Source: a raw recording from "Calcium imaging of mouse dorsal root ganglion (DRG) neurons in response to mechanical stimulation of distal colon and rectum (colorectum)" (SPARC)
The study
The authors remove mouse colorectum with its spinal nerves and DRGs from T12 to S1, keep them connected in warm Krebs solution, and image ganglia while stimulating the colorectum mechanically (distension, mucosal shear) and then chemically. They ask which sensory neurons respond and in which ganglia they lie.

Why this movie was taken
It is one of many recordings, not chosen for its content. It shows the L1 ganglion of a female mouse, 15.5 weeks, saline group. The file name indicates mucosal shear, fluid flow along the colorectal lining (20-30 ml/min in the record). VGLUT2 sensory neurons express GCaMP6f (brighter when calcium rises); widefield. Only a small share of a ganglion's neurons serve the colon. Top: fluorescence as deposited, reduced in size. Bottom: same field, aligned, each spot's rise over its baseline relative to its surroundings (black none, white 4%), lightly smoothed; it hides whole-field changes, and movement, focus shifts or debris can light it up. Rings or crescents there are probably dust. 175 frames, 0 to 34.8 s, one in 12 kept, so brief events can be missed. Stimulus onset and scale are not recorded; the record's pixel size and frame rate do not fit this file.

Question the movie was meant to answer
Do any neurons in this ganglion change their calcium signal during the recording, and if so which, when and for how long?

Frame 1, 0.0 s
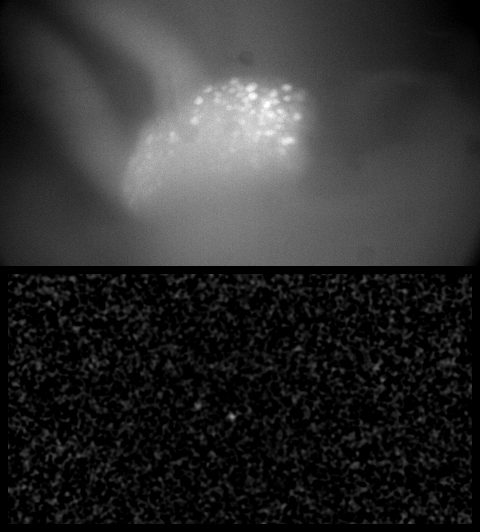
The L1 ganglion holds the cell bodies of sensory neurons whose axons run out to the periphery, some to the colorectum, and centrally toward the spinal cord. Here the ganglion is a pale mass with dozens of bright, round somata crowded at one end and a looser row along the opposite flank; the paler bands joining it are probably nerve or root. VGLUT2 marks most glutamatergic sensory neurons, so GCaMP6f labels many cells unrelated to the gut. Resting brightness reflects expression, depth and focus as well as calcium, so the brightest cells are not necessarily active.

Flow over the colorectal lining should deform mechanosensitive endings. In responsive afferents, spikes travel up the axon and can invade the soma, where voltage-gated calcium channels open and GCaMP6f brightens within a fraction of a second, then fades more slowly as calcium is cleared. Only a few cells should do this.

At present the ganglion is largely quiet: the bright cluster shows no rise above its surroundings. Two small spots stand slightly above the noise within the dimmer part of the ganglion, beside that cluster. They may be neurons already active, perhaps spontaneously, but one frame cannot exclude noise or movement, and stimulus timing is unknown.

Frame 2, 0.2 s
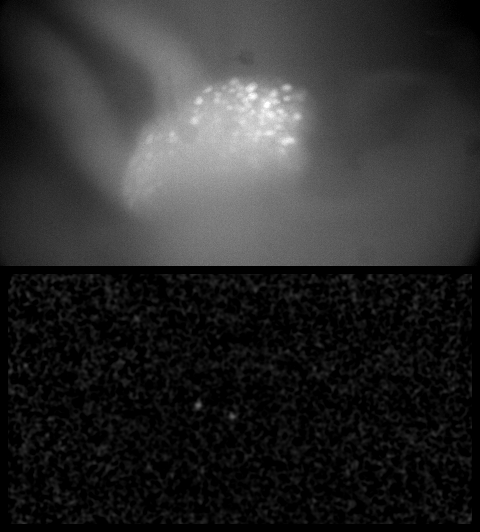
Two small sites in the dimmer part of the ganglion, beside the bright cluster, still stand above their surroundings 0.2 s later and in the same places. That makes random noise a poor explanation and two active somata more likely. Their signals diverge slightly: the site farther from the cluster is stronger, while the one nearer it is weaker. Movement of the whole ganglion would tend to shift both together, so separate calcium changes fit better, although differences this small could still be flicker.

If these are neurons, the first may still be admitting calcium with recent spikes while the second is clearing it. In DRG somata GCaMP6f usually needs 1 to 2 s to return to baseline, and one spike can raise it by about 3% (PMC6513768), so a signal lasting 0.2 s could follow a single spike. Neither site matches a conspicuous resting soma, so they may be dim or deeper cells. The bright cluster remains quiet, and nothing yet links this activity to shear.

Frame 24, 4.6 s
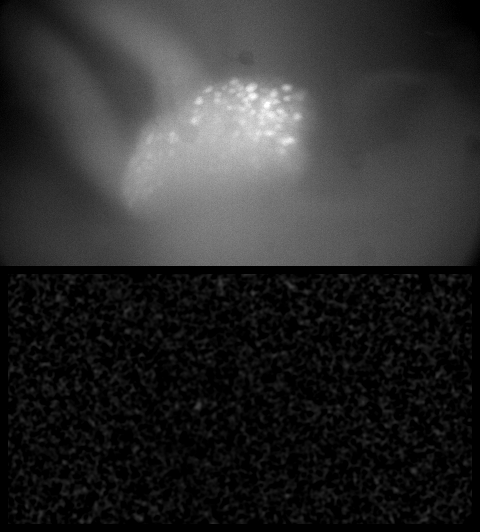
The two candidate neurons in the dimmer part of the ganglion keep raised calcium for most of these four seconds, but on different schedules. The one farther from the bright cluster stays high until about 2.6 s, dips near 3.0 s, partly recovers by 3.6 s and then declines, though it is still clearly raised at 4.6 s. The nearer one is faint from 0.4 s, climbs back from about 2.4 s, stands out until about 4.0 s and is lost in the noise by 4.6 s.

A single spike's GCaMP6f signal in DRG somata is usually gone within 1 to 2 s, and signals start to add up once firing exceeds about 0.5 per second (PMC6513768). The farther cell's long plateau therefore probably reflects repeated spiking, with pumps and mitochondria clearing the calcium as firing slowed. The nearer cell's return argues against simple bleaching and suggests renewed firing, though its rise is small. The ganglion itself holds its position throughout. Separate timing in unmoved tissue looks more like ongoing spontaneous activity than a shared response to shear. The bright cluster remains quiet.

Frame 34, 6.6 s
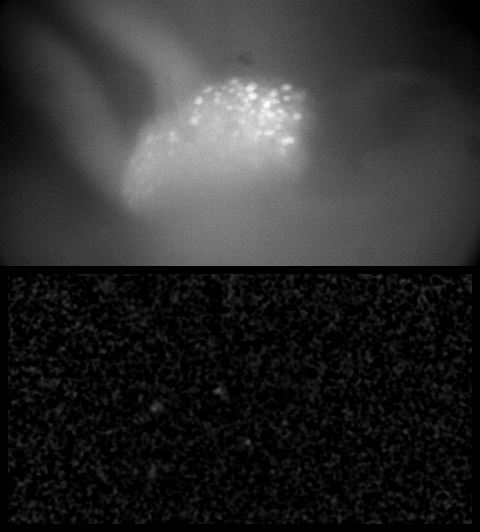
A different set of neurons becomes active just after the ganglion is tugged. At 4.8 s the whole ganglion shifts by a few percent of a soma's width and stays displaced, which probably marks flow starting in the attached colorectum; in distension recordings of this ganglion it shifts in the same way, in steps of about 5 s like the pressure steps used. About 1.2 to 1.6 s later two sites rise almost together. One lies in the looser row of somata along the flank, the other in the pale tissue between that row and the bright cluster; both are detectable by 6.2 s and clear by 6.6 s, as expected if spikes add calcium faster than it is cleared. A weaker spot deeper in the pale ganglion has been climbing slowly since about 4.8 s, perhaps a slowly firing cell, while the farther cell from before fades to near noise by about 6 s.

The shift alone should light the edges of the brightest somata first, yet the cluster stays dark, so local calcium entry fits better. Near-simultaneous onset soon after the tug favours a shared input such as shear, though coincidence among spontaneously firing cells cannot be excluded.

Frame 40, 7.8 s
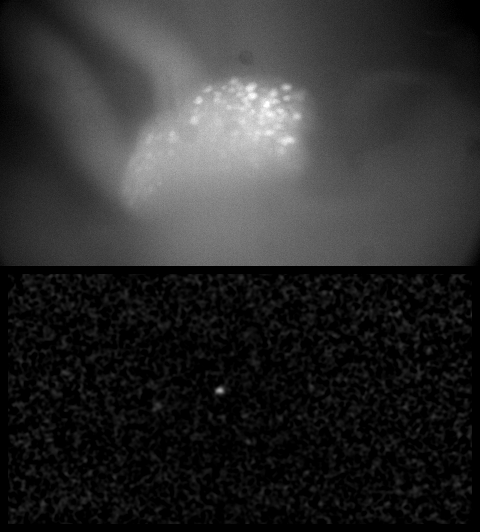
One neuron, in the pale tissue between the flank row and the bright cluster, now emerges as the clearest responder so far. The site that needed confirming at 6.6 s persists in every frame and climbs steadily to its strongest level by 7.8 s, as a compact, soma-sized spot. A single spike should make GCaMP6f rise quickly and then decay, so a climb lasting over a second suggests repeated spikes, each adding calcium before the last load is cleared. The rise is only a few percent, but out-of-focus ganglion light probably dilutes the true change.

The flank-row site holds until about 7.2 s, then fades almost into the noise, as if its firing slowed and clearance took over. Its blurrier signal may come from a deeper cell. The weak deep spot fades too. These cells therefore shared a start but not a time course, which differently adapting afferents or independent spontaneous firing could both explain. The bright cluster stays quiet, arguing against tissue movement.

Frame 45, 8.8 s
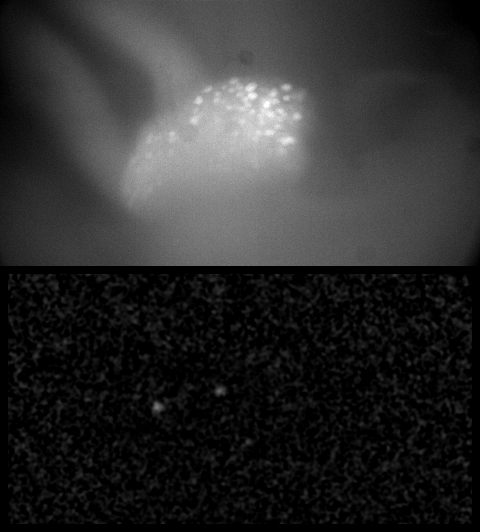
The two active neurons now trade places: the flank-row cell reloads with calcium while the cell between it and the bright cluster partly clears its own. The flank-row site, almost lost at 7.8 s, is back by 8.0 s and builds to its strongest level yet at 8.8 s, so its earlier fade was a pause rather than the end of its response. A second climb in the same place suggests renewed, repeated firing. The other cell dims until about 8.4 s, then levels off still clearly raised. Clearance alone should keep lowering it, so it is probably still firing, but more slowly.

Opposite trends in neighbouring cells fit independent spike trains better than a common movement. A slight focus change could brighten one depth and dim another, and the second cell's signal does become blurrier, but the bright cluster shows no matching change. Bursts out of step could be spontaneous firing or afferents responding differently to shear.

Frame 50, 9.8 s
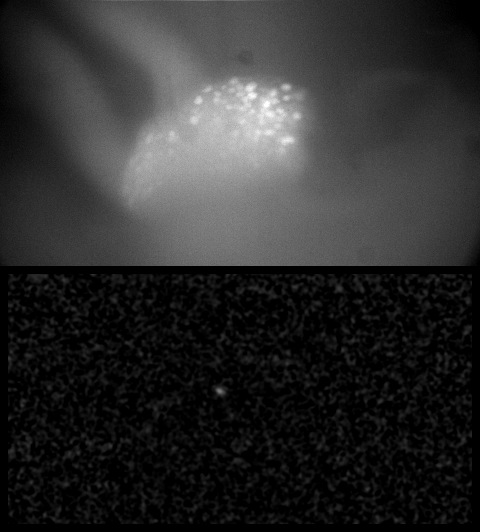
The flank-row neuron now stops loading calcium and clears it, while the neuron between it and the bright cluster reloads. The flank-row signal holds until about 9.0 s, then falls frame by frame and is lost in the noise by 9.8 s. This smooth decline over roughly 0.8 s, with no step back up, is what pumps, exchangers and mitochondria should produce once spiking ceases or becomes sparse. Its second episode thus lasted about a second and a half, and it ends while the ganglion is still displaced, so a flow-driven response would have to adapt.

The other neuron recovers part of its earlier loss by 9.0 s and stays clearly raised. With clearance this fast in its neighbour, a signal sustained for more than three seconds probably needs continuing calcium entry, which supports ongoing firing. The flank-row cell therefore looks intermittent and this one more tonic. A tiny spot at 9.2 to 9.4 s sits exactly where the early site nearer the bright cluster was active in the first seconds, so that neuron has probably fired again, briefly.

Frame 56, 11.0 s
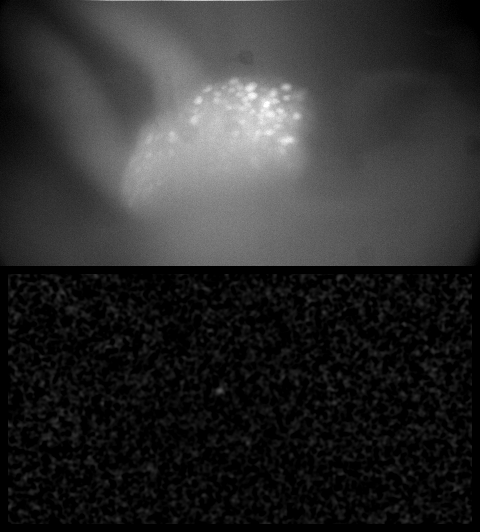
The neuron between the flank row and the bright cluster finally begins to lose calcium, after a raised signal of more than four seconds. It climbs once more to a late peak at 10.4 to 10.6 s, then drops to a small spot by 11.0 s. A fall this quick is what clearance should produce once spikes stop or become sparse, which supports the idea that continuing entry sustained the plateau. With only one low frame, though, this could still be a pause like the flank-row cell's.

Just deeper in the pale ganglion, the early neuron nearer the bright cluster is raised again from 10.0 to 10.4 s and gone by 10.6 s. This brief rise, less than a second after its last, suits a spike or two at a time. Because it was already active before the ganglion was displaced, its firing probably does not need flow. Its neighbour stays up as it fades, so the two are not simply moving or defocusing together. The flank-row cell and bright cluster remain quiet.

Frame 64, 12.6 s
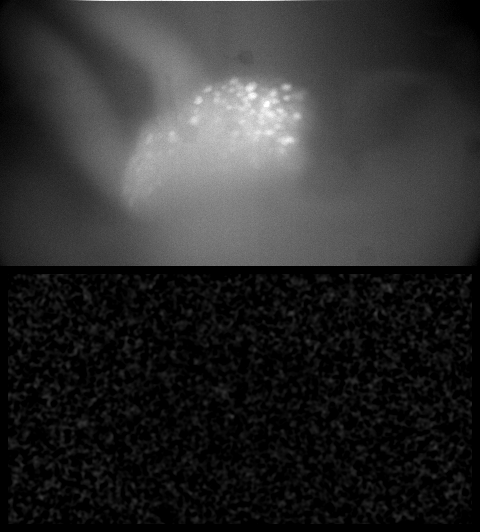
The ganglion returns almost to quiet as its most persistent neuron finishes clearing its calcium. The cell between the flank row and the bright cluster keeps a small raised signal through 11.4 s, blurs by 11.6 s and is barely separable from noise from 11.8 s onward. Its low level at 11.0 s was therefore the start of a real decline rather than a pause. The fall from 10.6 s takes just over a second, close to the 1 to 2 s GCaMP6f usually needs in DRG somata after a spike (PMC6513768), so ordinary clearance after firing stopped is enough to explain it.

The early neuron nearer the bright cluster rises again at 12.0 s, holds until about 12.4 s and is only a trace by 12.6 s: its third brief bout since 9 s, in exactly the same place. It fires independently of its declining neighbour. The bright cluster and flank-row cell stay quiet. The ganglion is still displaced, so if this reflects flow, the decline of the main responder looks more like adaptation than the end of the stimulus, though a lull in spontaneous firing remains possible.

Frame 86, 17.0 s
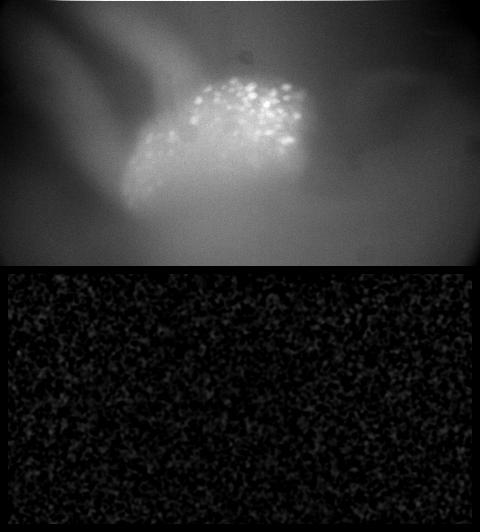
A new neuron seems to go through a full calcium episode at the tapered end of the ganglion, far from the bright cluster. Its compact signal is barely above the noise at 13.4 and 14.0 s, strongest near 15.2 s, weaker at 16.2 s and gone by 17.0 s. A slow build over more than a second suggests repeated spikes adding calcium faster than it is cleared, followed by extrusion once firing slowed. The site lies at the ganglion's margin and matches no conspicuous soma, but its rise of about 2.6% has no matching shift of the ganglion and neighbouring margins stay dark, so movement is a poor explanation.

A fainter site rises at 14.8 to 15.2 s and again near 15.8 s between the flank row and the bright cluster. It lies more than a soma's width from the cell that was active until 11 s, so it is probably a different, dim neuron, though still close to the noise. The bright cluster stays quiet throughout. The ganglion is still displaced, so flow is probably continuing. Both cells start about eight seconds or more after that displacement began, which looks more like scattered, independent firing than one shared response at shear onset.

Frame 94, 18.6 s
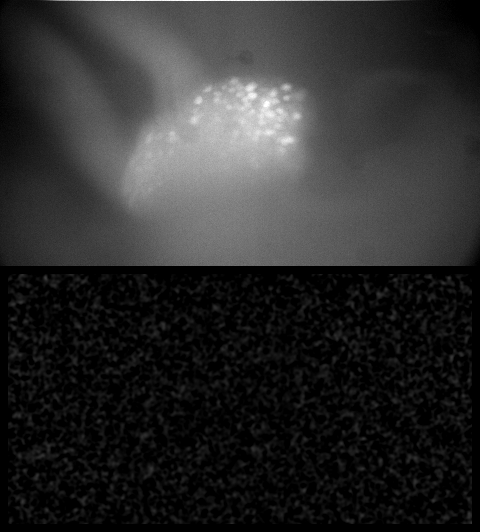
The ganglion is close to quiet, with no neuron building a clear calcium load over these 1.6 s. The one site worth following is at the tapered end, at or beside the neuron that was active around 15 s. A faint, soma-sized spot holds its place there from 17.8 to 18.4 s and is barely separable from the noise by 18.6 s. If it is that neuron, a few sparse spikes are probably adding small calcium steps that are soon cleared, but the rise is so small that noise could explain it. A still fainter spot between the flank row and the bright cluster, near 17.2 s, sits at the dim site seen around 15 s and not at the earlier tonic neuron.

The earlier responders have not visibly resumed firing, and the bright cluster stays quiet. The ganglion remains displaced, so flow has probably not paused. A lull like this fits adaptation of flow-sensitive endings, or a gap in intermittent spontaneous activity.

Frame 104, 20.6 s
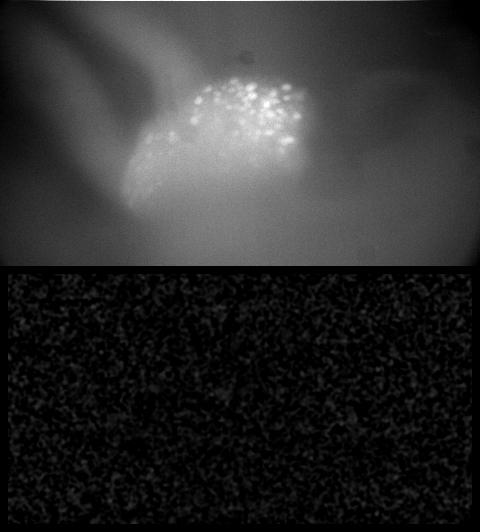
Two neurons in the tapered end show a short calcium rise together before the ganglion falls quiet. A compact spot beside the site followed since about 15 s strengthens by 19.0 s, is strongest at 19.2 to 19.4 s and is gone by 20.0 s. A second spot a few soma widths away, also in the tapered end, appears by 19.2 s, peaks at 19.4 to 19.6 s and fades with it. Brief bursts of spikes followed by calcium clearance would fit, since each rise lasts under a second. Their near-joint timing could reflect a shared input or a small local movement.

An elongated patch of tissue well outside the ganglion, where no somata are seen, also lights up at 19.0 to 19.4 s, so something other than neuronal calcium, perhaps drifting debris, is also producing signal at this moment. Both tapered-end sites outshine it, and compact spots are less easily explained that way, but this episode is less secure than the slower one around 15 s. By 20.6 s no neuron is convincingly raised, the bright cluster remains quiet, and the earlier flank-row and tonic cells have not resumed.

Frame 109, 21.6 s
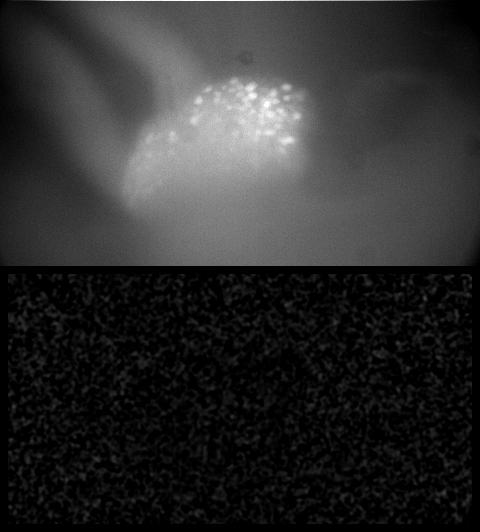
The ganglion stays quiet for this whole second: no neuron builds a calcium load that outlasts the flicker between frames, and neither the flank-row cell, the tonic cell nor the tapered-end site rises again. The bright cluster is also silent, so its strong resting glow still reads as high expression or good focus rather than firing.

This quiet is informative, because the flicker is, if anything, weaker over the bright ganglion than in the dim tissue around it; a rise of the size seen near 8 s should stand out. Sensory somata usually rest silently, with pumps and exchangers holding calcium low until spikes arrive, and most neurons here probably do not serve the colon. Single spikes, or firing in deep cells diluted by out-of-focus light, could still be missed. The ganglion is still displaced from its starting position, so flow has probably not stopped; the lull is more likely adaptation or a gap in spontaneous firing.

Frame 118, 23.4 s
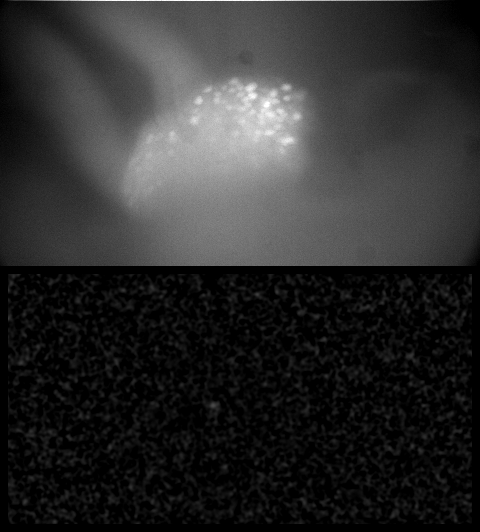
A neuron that has been silent so far begins to load calcium in the pale tissue between the flank row and the bright cluster. A faint, soma-sized rise is detectable there by 22.2 s, stays in the same place in every later frame, and becomes more compact and stronger by 23.2 to 23.4 s. It lies about two soma widths from the cell that was tonic near 8 s, so the two are probably separate neurons. A climb lasting over a second suggests repeated spikes rather than one, though the rise is less than half that cell's.

Two earlier cells also stir. The early neuron nearer the bright cluster gives a brief rise at 21.8 to 22.0 s, like its bouts around 10 and 12 s, and the flank-row site lifts slightly at 22.2 to 22.4 s but is lost by 23.2 s, probably because of sparse spikes soon cleared. Three cells active within a second could share an input, but the flank-row rise is barely above the noise and the nearer cell has fired irregularly from the start, so coincidence is at least as likely. The bright cluster stays quiet, so tissue movement is a poor explanation.

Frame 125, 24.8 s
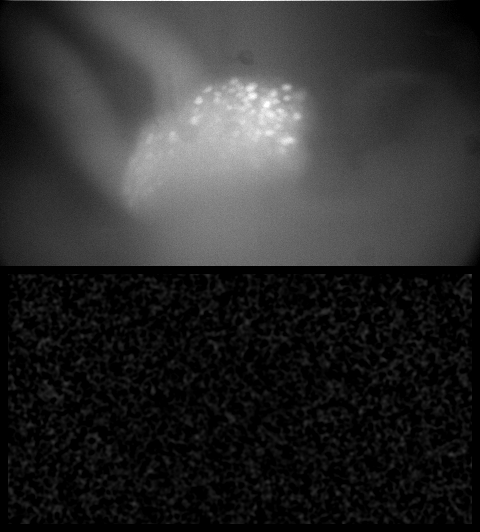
The newly active neuron between the flank row and the bright cluster breaks off its calcium rise: the compact spot at 23.4 s can no longer be told from noise at 23.6 s and shows only a doubtful trace near 24.2 s. Spiking probably stopped or became sparse, letting pumps and exchangers clear a load that was small to begin with. A loss within 0.2 s is quick for GCaMP6f, but a signal so near the noise needs to fall only a little to disappear, and noise may have flattered its last peak.

This episode lasted little more than a second, against over four in its neighbour near 8 s. The early neuron nearer the bright cluster may lift faintly at 24.0 to 24.2 s. The flank-row cell stays quiet, so the small rise at 22 s did not grow into the seconds-long activity that followed 6.6 s. That weakens the case for a shared input, though a brief or weak one remains possible. The bright cluster shows no rise either, leaving the ganglion nearly quiet again.

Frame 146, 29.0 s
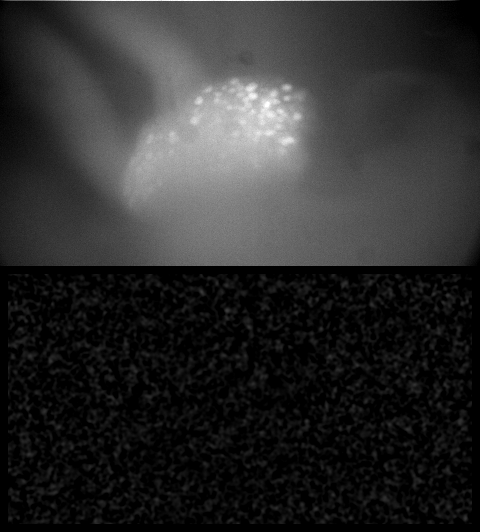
The early neuron nearer the bright cluster fires another bout, then the ganglion relaxes and falls quiet. Its compact calcium rise builds from 25.2 s, peaks at 25.6 s, declines until about 26.4 s and is lost by 26.8 s. It sits in exactly the place that was active in the first seconds and in the brief bouts since. A short burst of spikes, then clearance by pumps and exchangers, would produce this, and GCaMP6f decay alone could account for the fading tail.

At 26.8 s the ganglion springs most of the way back to its starting position and has settled there by about 28 s, which probably marks the end of flow. No neuron rises at that moment, so nothing here looks like an off response within two seconds. The flank-row cell, the cells between it and the bright cluster, and the bright cluster itself stay silent. Because this bout ends before the ganglion moves back, and the same cell was active before the ganglion was first displaced, sparse spontaneous firing explains it better than shear.

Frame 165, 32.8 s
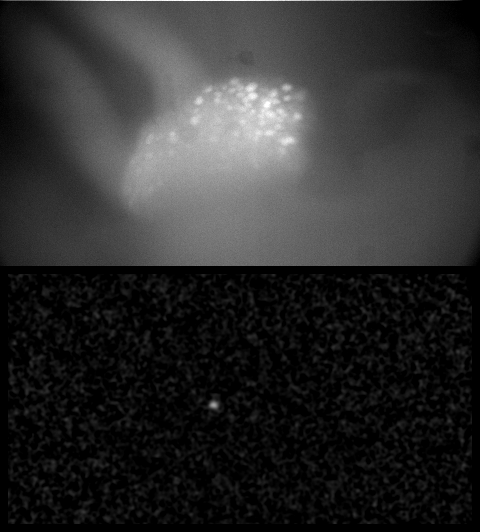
The neuron that rose near 23 s, between the flank row and the bright cluster, fires again and takes on a clear calcium load by 32.8 s, after a ganglion-wide quiet through 30.8 s. It rises faintly at 31.6 s, weakens at 32.2 s, then jumps to a compact, soma-sized spot within 0.6 s. Sparse spikes whose calcium was largely cleared, followed by a denser burst, would explain that order. The jump is steeper than its weak climb near 23 s, so its firing pattern seems to vary between bouts.

The early neuron nearer the bright cluster is also up from 31.4 to 32.0 s, faint at 32.2 s and gone as a clear spot by 32.8 s: one more of its brief bouts. Its fall while the neighbour rises argues against shared movement, and the bright cluster stays dark. The flank-row cell does not join in. All this comes about five seconds after the ganglion moved back to rest, when flow has probably ended, so these bouts look spontaneous or like a late after-discharge rather than a response to ongoing shear.

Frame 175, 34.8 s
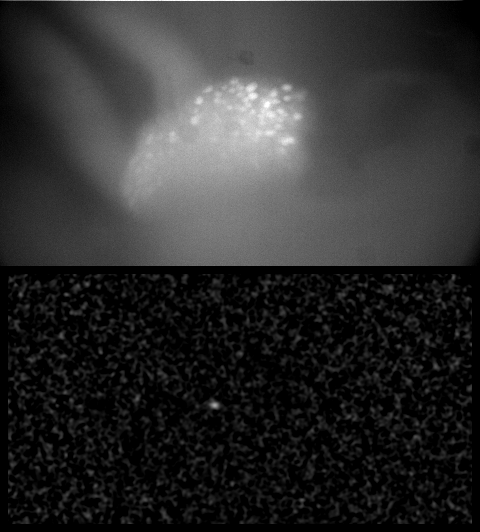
The neuron that rose near 23 s now holds its calcium high instead of clearing it. Its compact, soma-sized signal stays in place in every frame from 32.8 to 34.8 s, with only small ups and downs. Calcium from one short burst should have largely faded within two seconds, since GCaMP6f in DRG somata usually returns to baseline in 1 to 2 s (PMC6513768), so continued spiking probably balances extrusion; slow release from internal stores is less likely but not excluded.

No other cell clearly joins it: the flank-row neuron and bright cluster stay quiet, and the stronger flicker at 34.8 s covers tissue and background alike, so it is noise. The recording ends with the cell still active, so this bout lasts at least two seconds and is the largest rise in the recording, about 3.5%, matched only by its neighbour near 8 s. The ganglion has been back at its starting position since about 28 s. Firing this long after the probable end of flow is better explained as spontaneous or as a delayed after-discharge than as a direct response to shear.

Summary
The L1 ganglion holds sensory cell bodies. Spikes invading them open calcium channels and brighten GCaMP6f, and pumps and exchangers then clear the calcium. Over 35 s most neurons, including the bright cluster, stayed quiet. Two dim cells beside the cluster were active from the start. The farther one faded by about 6 s; the nearer one fired brief, irregular bouts throughout (up to 4.2 s, near 9.3, 10.2, 12.2, 21.9 and 25.6 s, and 31.4 to 32.2 s).

The ganglion was tugged slightly at 4.8 s and sprang back at 26.8 s, probably the period of flow: two other shear recordings show a similar shift, and in two distension recordings of this ganglion the tissue shifts in four steps of about 5 s, like the published pressure steps (PMC6513768). Within 1.2 to 1.6 s of the tug a flank-row cell and a cell between it and the cluster began to rise; they lasted to about 9.6 and 11.4 s. A site at the tapered end rose from 13.4 to 16.6 s, and two sites there rose briefly near 19.4 s. A separate cell rose weakly at 22.2 to 23.4 s and strongly from 32.4 s to the end.

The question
Yes, a few neurons change. The best supported are the cell at about 6.2 to 11.4 s (frame 7.8 s), its neighbour about two soma widths away (frames 23.4 and 34.8 s), the flank-row cell (about 6.0 to 9.6 s in two humps, frame 8.8 s), the two early cells (frame 0.2 s) and the tapered-end site near 15 s (frame 14.8 s). The 17.0 s frame shows the quiet state. Rises are only about 2 to 4%, and brief events may be missed.

Stimulus timing is not recorded, but the tug suggests which cells could be shear-driven. The flank-row cell is the best candidate: it starts soon after the tug, fires at nearly the same time (7.0 to 9.6 s) in another shear recording of this ganglion, and fires during the first three distension steps in both distension recordings. Its neighbour shares the onset but did not respond in that second shear recording. The two early cells fire before the tug and the late cell is strongest about five seconds after the return, so these are probably spontaneous.

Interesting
1. The flank-row cell falls silent around 10 s although the ganglion stays displaced for 17 s more, apart from a faint rise near 22 s. It may be an adapting afferent sensitive to both shear and distension. Moderately sure of the link, since it rests on indirect timing. Test: record flow and pressure with the images, repeat with flow onset shifted, and include no-flow controls.

2. Two neurons about two soma widths apart are active at different times, 7.8 s and 34.8 s. They may have separate peripheral inputs or fire independently, with little coupling. Fairly sure they are separate sites, unsure why. Calcium in both stays up longer than the 1 to 2 s GCaMP6f usually needs to recover (PMC6513768), which suggests sustained spiking, with slow store release less likely. Test: simultaneous electrical recording, tetrodotoxin and gap-junction blockers.

3. The active cells match no conspicuous resting soma, while the brightest cells stay silent. Bright cells may belong to other sensory types, serve other targets, or buffer calcium with abundant indicator. Confidence is low, because a rise is easier to see in a dim cell and only a few cells were active. Test: trace neurons back from the colorectum and finish with high potassium to show which cells can respond.

